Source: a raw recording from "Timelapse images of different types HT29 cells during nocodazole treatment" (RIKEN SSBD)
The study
HT29 human colon carcinoma cells, which form apical cell-cell junctions poorly, were filmed while microtubules were depolymerised with nocodazole. The set has seven recordings: DIC films, and spinning-disc confocal films of myosin light chain, F-actin (with or without alphaE-catenin siRNA) and a RhoA FRET biosensor.

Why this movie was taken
It is the myosin recording of the set. Cultured cells were transfected with MLC2-EGFP, the EGFP-tagged regulatory light chain of myosin II (greyscale, brighter means more signal). The nocodazole dose is inferred to be 10 µM. Single panel, spinning-disc confocal, 60x oil, 37 °C; 33 frames, 2 min apart by the archive's interval, covering 0 to 64 min after the first frame; 0.108 µm per pixel as shown. The time of drug addition is not recorded; a position jump between frames 4 and 5 (6-8 min) may mark it. It is unknown whether this is one plane or a projection. The signal is weak, and a faint fixed line pattern is likely camera noise. The view is cropped, lightly smoothed and enlarged 2x, with one fixed contrast and no bleaching or drift correction. There is no second marker for membranes, junctions or nuclei.

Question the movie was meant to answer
Does the distribution or intensity of myosin light chain, or the shape of the cells, change during nocodazole treatment, and if so when and where?

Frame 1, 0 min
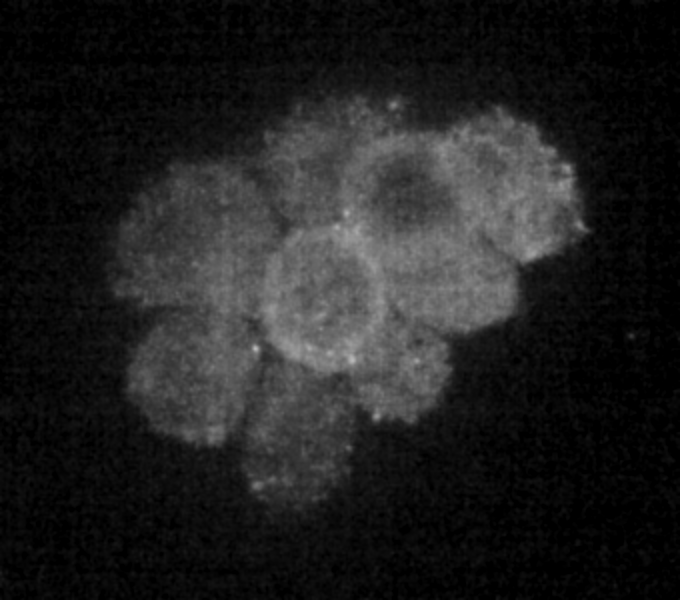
This is a small island of about eight or nine HT29 colon carcinoma cells, and the protein being followed, MLC2, is the regulatory light chain of myosin II. When Rho kinase or MLCK phosphorylates this light chain, myosin II assembles into filaments that pull on actin, tensing the cortex and, in well-polarised epithelia, the belt at apical junctions. Microtubules restrain this system: in other cells, nocodazole releases GEF-H1 from them, which activates RhoA and raises contractility. The experiment asks whether that happens in cells that build apical junctions poorly. EGFP reports where MLC2 is, not whether it is phosphorylated.

At this point the myosin looks mostly unassembled or too finely distributed to resolve. MLC2 fills the cytoplasm diffusely and is excluded from what is probably a nucleus in one upper cell. No continuous myosin belt outlines the cell contacts; only scattered puncta sit near contacts and along the ruffled free edges of the outer cells. The round central cell carries a brighter rim, roughly 2 µm thick, which could be cortical myosin, cytoplasm around a large nucleus, or mitotic rounding. Brightness differs between cells, probably through unequal expression. Drug has possibly not yet been added, so I treat this as a provisional baseline.

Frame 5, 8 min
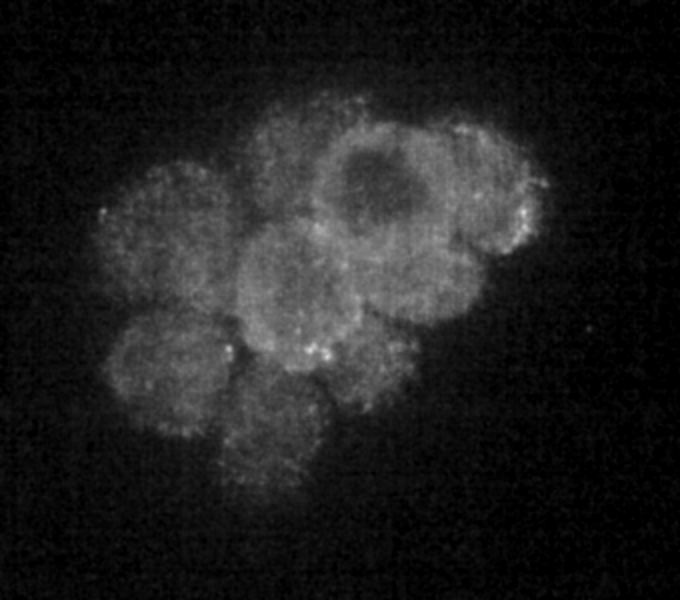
Myosin is starting to gather into local clusters, while most of it stays diffuse. Where the central cell meets its lower neighbour, the few MLC2 puncta become a short row by 4 min, and after a small dip at 6 min they form a compact, brighter cluster by 8 min, which probably reflects myosin II filaments assembling on actin near the contact. The outermost upper cell has a bright spot at its free margin from 2 min, and at 8 min an arc of MLC2 several micrometres long appears along that edge, as expected if the cortex there is contracting. Clustering is patchy, and no continuous junctional belt has formed.

The contact cluster begins to build before the 6–8 min position jump, so the jump cannot explain its start. If the jump marks drug addition, this early clustering is ordinary myosin turnover. The arc, and a roughly 1.5 µm narrowing of the island, coincide with the jump and could come from a new focal plane. The central cell's rim keeps its contrast, about 1.3 times the interior. A steady diffuse shell of this kind suits cytoplasm around a large nucleus or a rounded cell better than newly assembled cortical myosin.

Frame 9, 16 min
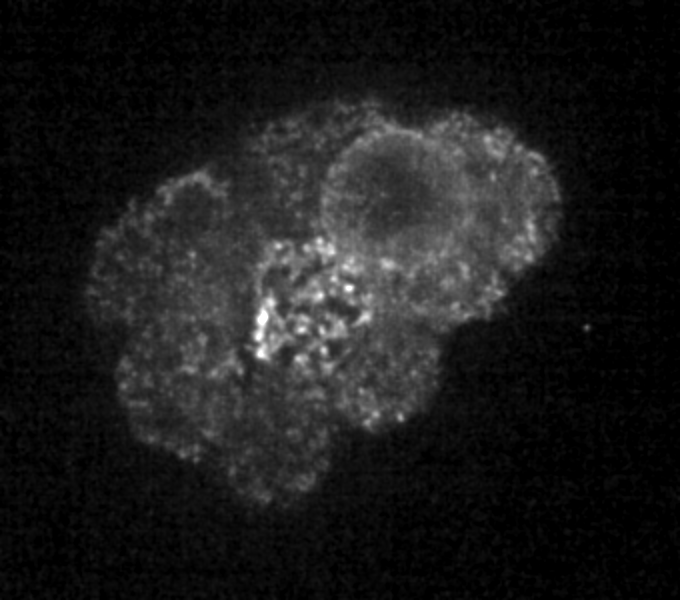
Myosin II in the central cell has switched abruptly from mostly diffuse to assembled. By 10 min MLC2 forms a beaded rim with internal foci, by 12 min a nearly continuous cortical ring, doubled along one side, and by 14–16 min the ring breaks up into a coarse mesh, brightest along one edge. The cell narrows from about 14 to 12.5 µm and loses its round outline, as expected if actomyosin contracts and pulls itself into foci. Most neighbours barely change as the ring forms, so a focus shift alone cannot explain it, although the later mesh may be cortex seen face-on. The island regains its width by 10 min, so its narrowing at 8 min was probably focal.

The upper-right cell already gains scattered puncta at 10–12 min, and the left, lower and wedged right-hand cells follow more weakly at 14–16 min: their haze falls, puncta appear, and clefts between them fill in. The round upper cell stays largely diffuse, with only a faint rim emerging. This fits microtubule loss releasing GEF-H1 and activating RhoA, as nocodazole does in breast cancer cells (PMC7399486), with each cell crossing a threshold at its own time, but neither is measured here. Early apoptosis of the central cell remains possible, though no blebs are evident.

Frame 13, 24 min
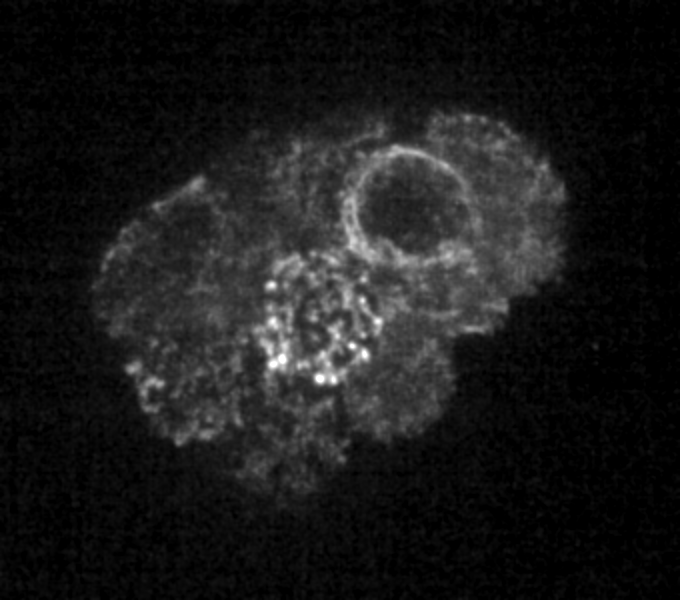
Myosin II assembly becomes strong in a second cell, the large round one in the upper part of the island. Its blurred rim sharpens at 20–22 min into a smooth MLC2 ring, doubled on one side by 24 min, as the interior haze falls and the ring shrinks from about 15 µm at 16 min to 12.6 µm. That resembles the central cell's ring at 12 min, so the ring is probably this cell's own cortex, with the dark centre perhaps its nucleus or cytoplasm beneath. The ring shrinks steadily over five frames, which favours contraction, though a focal shift could add to the sharpening.

The central cell stops narrowing, at about 13 µm, and its mesh condenses into round foci. An MLC2-rimmed hollow of about 5 by 3 µm at its edge at 18 min shrinks to about 2 µm by 20 min and is nearly gone by 24 min. Blebs are typically retracted over 1–2 min by a rebuilt cortex (PMC4632591), so this is probably a bleb, and blebbing can no longer be excluded.

The lower-left cell gains coarse foci at 22–24 min, and outer cells form linear bands along some free margins. The wedged right-hand cell draws in its free edge from about 9.5 to 7.5 µm between 16 and 20 min, a second local contraction. The lower-right cell keeps only faint puncta, so the response remains unsynchronised.

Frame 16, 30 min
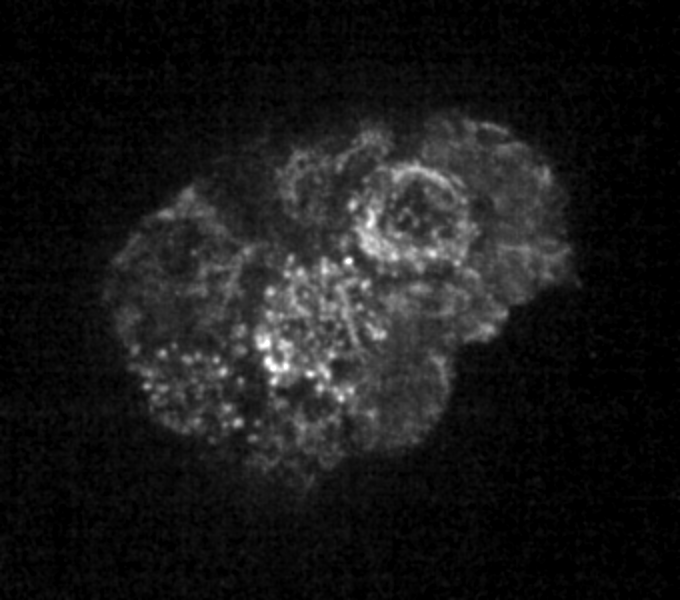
The round upper cell now follows the central cell's course: its smooth myosin ring contracts, thickens and starts to break into foci. The ring narrows from 12.6 to about 9.9 µm in 6 min, close to 0.45 µm per min, while its dark interior shrinks from roughly 10.4 to 8 µm. MLC2 puncta appear inside from 26 min and multiply by 30 min, and others stay outside the ring, as if it leaves part of the cortex behind. The inner ones are probably cortical foci nearer the cell's pole, so a focal shift could contribute to both the puncta and the shrinkage.

The lower-left cell's myosin resolves into many separate round foci by 28 min. The central cell stays punctate without narrowing further, but a linear band up to 10 µm long appears along one side at 28–30 min, perhaps an actomyosin cable or a cortical fold. The left and upper-middle cells gain MLC2-lined margins as the haze between them falls, suggesting they draw apart, although no membrane marker confirms it. MLC2 also gathers at the wedged right-hand cell's shortened free edge from 26 min. The lower-right cell remains mostly diffuse, gaining only a short edge band, so responses still differ between cells.

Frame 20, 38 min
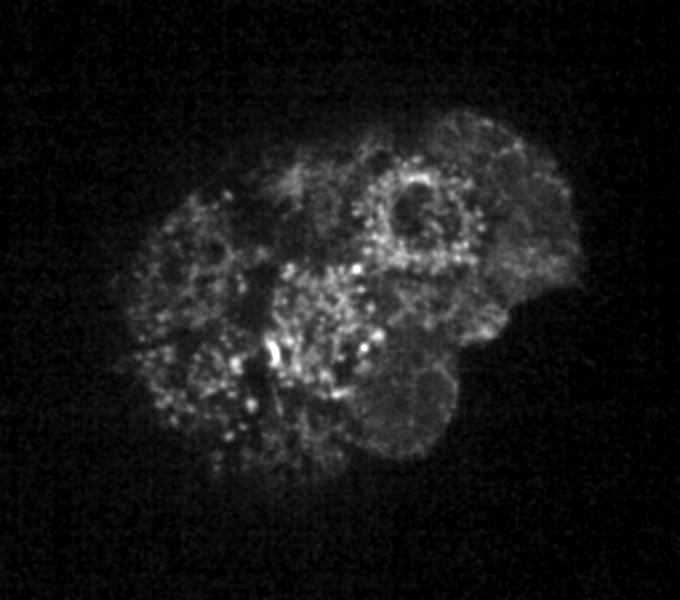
Coarse myosin clustering now reaches the left cell, while the lower-right cell still holds out. The left cell's haze and marginal bands give way to an MLC2 mesh around small hollows at 34–36 min, then to scattered puncta by 38 min. It narrows by roughly 2 µm, and a dim cleft opens beside the central cell, consistent with contraction pulling the two apart, though without a membrane marker the cleft could be cytoplasm out of focus. The upper-middle cell's myosin gathers into a compact tuft.

The round upper cell's ring fragments into a granular collar from 32 min. It narrows only from about 9.9 to 9.1 µm by 34 min and then holds, with foci left outside it to about 13 µm. As in the central cell, narrowing stalls as the ring becomes foci, possibly because separated clusters transmit tension poorly around the cortex. Yeast rings deprived of actin polymerisation likewise collapse into clusters about 1 µm apart that stop contracting (PMC5584170). The central cell's linear band is lost by 38 min, so a stable cable is unlikely. A small myosin loop at its edge condenses into a 4 µm bar.

The upper-right cell, punctate early on, now shows only weak strands. The lower-right cell stays diffuse but rounds into a smooth disc, with a thin MLC2 rim and a curved line setting off a small lobe, possibly early cortical recruitment or a bulge.

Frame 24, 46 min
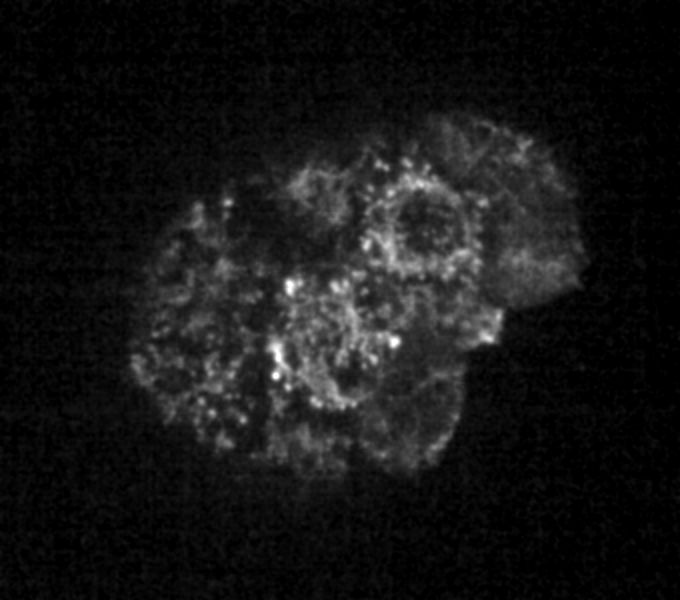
The lower-right cell finally recruits myosin, but almost only to its free margin, while the early responders rearrange theirs. From 40 min an MLC2 band builds there, reaching more than twice the interior signal by 46 min, and a curved line setting off a lobe beside it lengthens; inside, the haze thins with only faint texture and a few puncta. Cortical recruitment therefore fits better than simple swelling. The upper-right cell, punctate early in the movie, shows weaker puncta and strands near its free margin.

In the central cell, many round foci give way to a finer mesh, so these clusters probably exchange or redistribute myosin rather than being end-stage aggregates. The lasting bar dims and breaks into beads by 46 min. Two MLC2-poor hollows appear at its right side, next to its neighbours: the upper is about 3 µm across at 42 min and partly refills with puncta by 46 min, while the lower, about 2.5–3 µm, keeps enlarging behind a myosin arc. Blebs whose cortex is being rebuilt would fit, as would vacuoles or gaps opening between the cells.

The round upper cell keeps its collar and a ring of about 9.3–9.5 µm, showing no renewed contraction. The wedged right-hand cell's free edge shortens again, from about 7.5 to 6 µm, with its MLC2 packed into a bright block.

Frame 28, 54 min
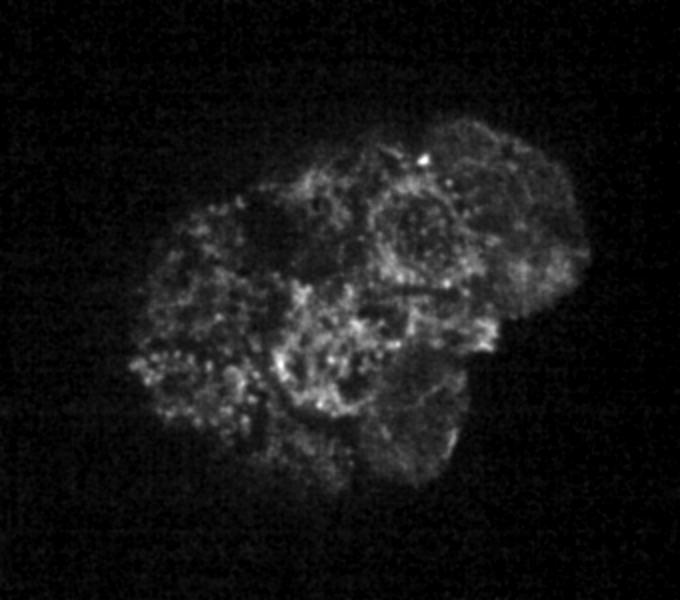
Myosin is still turning over inside the early responders without further narrowing. In the central cell the brightest foci are lost and MLC2 joins into a coarser, connected network, denser along the left and lower edges. The upper hollow reopens from 50 min and by 54 min has an MLC2-lined wall, while the lower one persists without clear growth. Blebs are usually retracted within a minute or two (PMC4632591), so the lower hollow has lasted too long for a single ordinary bleb. A vacuole, a small lumen or a gap beside a neighbour is more likely there, while repeated blebbing could still explain the upper one.

A dark slit beneath the round upper cell lengthens from about 4 to 8 µm, and another edges the central cell's lower-left side, as if contracted cells were pulling off their neighbours. The upper cell's collar becomes finer and dimmer, and its ring widens from about 9.5 to 10.6 µm, perhaps as cortical tension eases. Some dimming may be focus or bleaching, as the whole island blurs at 50 min, and refocusing could also change the ring's apparent width.

The upper-right cell gains fine strands. The lower-right cell keeps its MLC2 marginal band, strongest at 48–50 min and still about 1.8 times the interior at 54 min, and an inner strand, so its cortical recruitment is modest but sustained.

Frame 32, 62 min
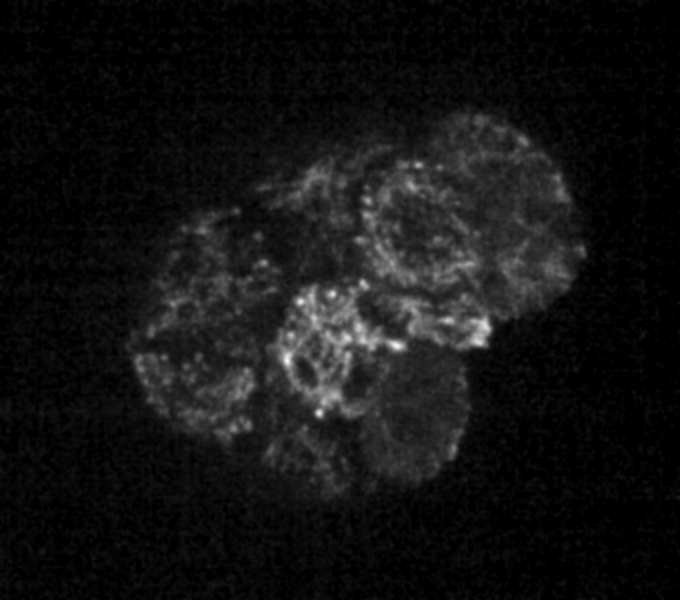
The central cell's myosin network compacts again at about 58–62 min, after a long period of rearrangement without narrowing. Its dense MLC2 mesh goes from roughly 10 to 8 µm wide, while its length holds near 14 µm. The lower hollow, formerly within the mesh, now lies beside it with a faint MLC2 wall, so the whole profile barely narrows. Contractile cortex probably gathers to one side, leaving a myosin-poor vacuole, bleb or intercellular gap at the other. A second MLC2-lined hollow, 3–4 µm long, becomes distinct in the mesh by 62 min.

The small cell wedged beneath the round upper cell condenses its myosin into brighter strands running toward its free edge, which is now about 5 µm long. It is one of the clearer lasting contractions in the island. The upper cell's collar loosens into several strands and beads without contracting, and the lower-left cell's round foci give way to a finer mesh. Linear strands fan out from the upper-middle cell's tuft, perhaps actomyosin cables under tension.

The upper-right cell gains a beaded free margin from 58 min, renewing the cortical recruitment it showed early in the movie. The lower-right cell loses its internal strand by 62 min and its marginal band thins, while the interior stays diffuse, so exposure time alone does not set the response.

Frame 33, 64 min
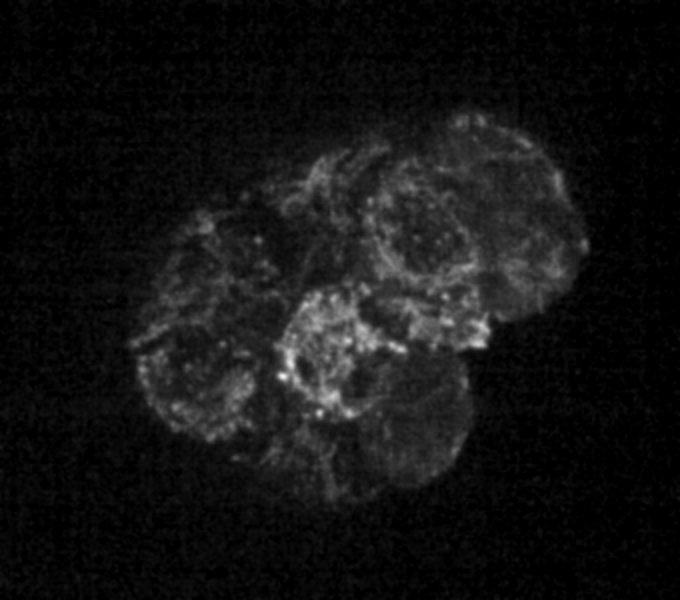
Myosin in the central cell stays assembled without clear further contraction: its dense MLC2 mesh remains about 8 µm wide. Discrete foci along its upper part merge into a more continuous network, the left edge thickens around a slightly smaller hollow, and the larger hollow keeps a faint MLC2 wall. Elsewhere the lower-left cell gains a more continuous marginal band, the left and upper-middle cells show clearer strands, and the upper-right cell's beaded rim smooths. So many simultaneous changes from beads to lines could partly reflect a small focal shift. The upper cell's collar dims at about 10.6 µm, and the lower-right cell stays largely diffuse with a fading rim.

Over the hour, MLC2 moved from haze to cortical rings in the two round cells, then to foci and meshes, while other cells formed puncta and marginal bands directly. The switch started in the central cell near 10 min and reached others at different times. Narrowing was local: brief in the central cell, about 16 min long in the upper cell, and slow at the wedged cell's free edge. No continuous junctional belt formed. Microtubule loss acting through GEF-H1 and RhoA remains plausible, but without a known drug time or control, this movie cannot establish it.

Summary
Myosin II pulls on actin once its light chain is phosphorylated and it assembles into filaments. In other cells, microtubule loss releases GEF-H1, which activates RhoA and promotes this assembly (PMC7399486, PMC7339229). In this HT29 island, MLC2 began mostly as cytoplasmic haze with scattered puncta (0 min). The central cell switched first: a beaded cortical rim at 10 min, a nearly continuous ring at 12 min and a coarse mesh by 16 min, as the cell narrowed from about 14 to 12.5 µm. The upper-right cell gained scattered puncta from 10–12 min, and most other neighbours followed at 14–16 min. The round upper cell's ring sharpened at 20–24 min and contracted from about 15 µm (16 min) to 9 µm (34 min), then broke into a granular collar by 38 min and widened slightly to about 10.6 µm by 54 min. The lower-left cell gained coarse foci from 22–24 min and the left cell a mesh, then puncta, at 34–38 min. The cell wedged below the upper cell shortened its free edge from about 10.6 to 5 µm over the hour. Myosin kept rearranging into networks and strands until 64 min. The lower-right cell stayed diffuse inside and recruited MLC2 only to its free margin, strongest at 46–50 min.

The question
Partly answered. MLC2 distribution clearly changes, from haze (0 min) to a central mesh (16 min), widespread foci and a collar (38 min), and networks and marginal strands (54–64 min). Total signal falls by roughly 40%, but bleaching and focus are uncorrected. The central region rises by about 15–20% at 10–14 min above its level just before the switch, and loses about 20% by the end, whereas the upper-right and lower-right regions lose about two thirds. This suggests redistribution rather than a general increase. Shape changes are local: the central cell narrows at 12–16 min, the upper cell's ring at 16–34 min, the left cell by about 2 µm at 30–38 min, and the wedged cell's free edge throughout, while dark clefts appear between some cells. No continuous junctional belt forms. Without a known drug time, an untreated control or a membrane marker, the movie cannot attribute these changes to nocodazole. The set's DIC film at 20 µM, also without a control, shows HT29 cells starting to bleb one by one over tens of minutes, so unsynchronised responses are not peculiar to this island.

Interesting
1. Narrowing stalls as rings fragment in the central and upper cells. Separated clusters may transmit tension poorly around the cortex. Yeast rings without actin polymerisation also form clusters that stop contracting (PMC5584170). I am moderately sure of the sequence but not of the cause, since a focal shift can mimic fragmentation. Z-stacks with an F-actin marker and laser ablation of rings and collars would test it.

2. Neighbours respond at different times and in different forms, and the lower-right cell largely holds out. Thresholds could differ with GEF-H1 level, cell-cycle stage or reporter expression. I am confident of the difference between cells, much less of its origin. Imaging microtubules and RhoA activity with MLC2 in the same cells, with washout and Rho-kinase inhibition, would show where the response diverges.

3. MLC2-lined hollows appear in or beside the central cell. One at 18 min shrinks within about 2 min, as a retracting bleb would (PMC4632591). Later, one opens, partly refills and reopens (42–54 min), and another lasts from 42 to 64 min, too long for a single ordinary bleb. The later ones could be repeated blebs, vacuoles, small lumens or gaps between cells. I am unsure which. A membrane dye, an extracellular fluid tracer and z-stacks would separate these, and a caspase reporter would check for apoptosis.

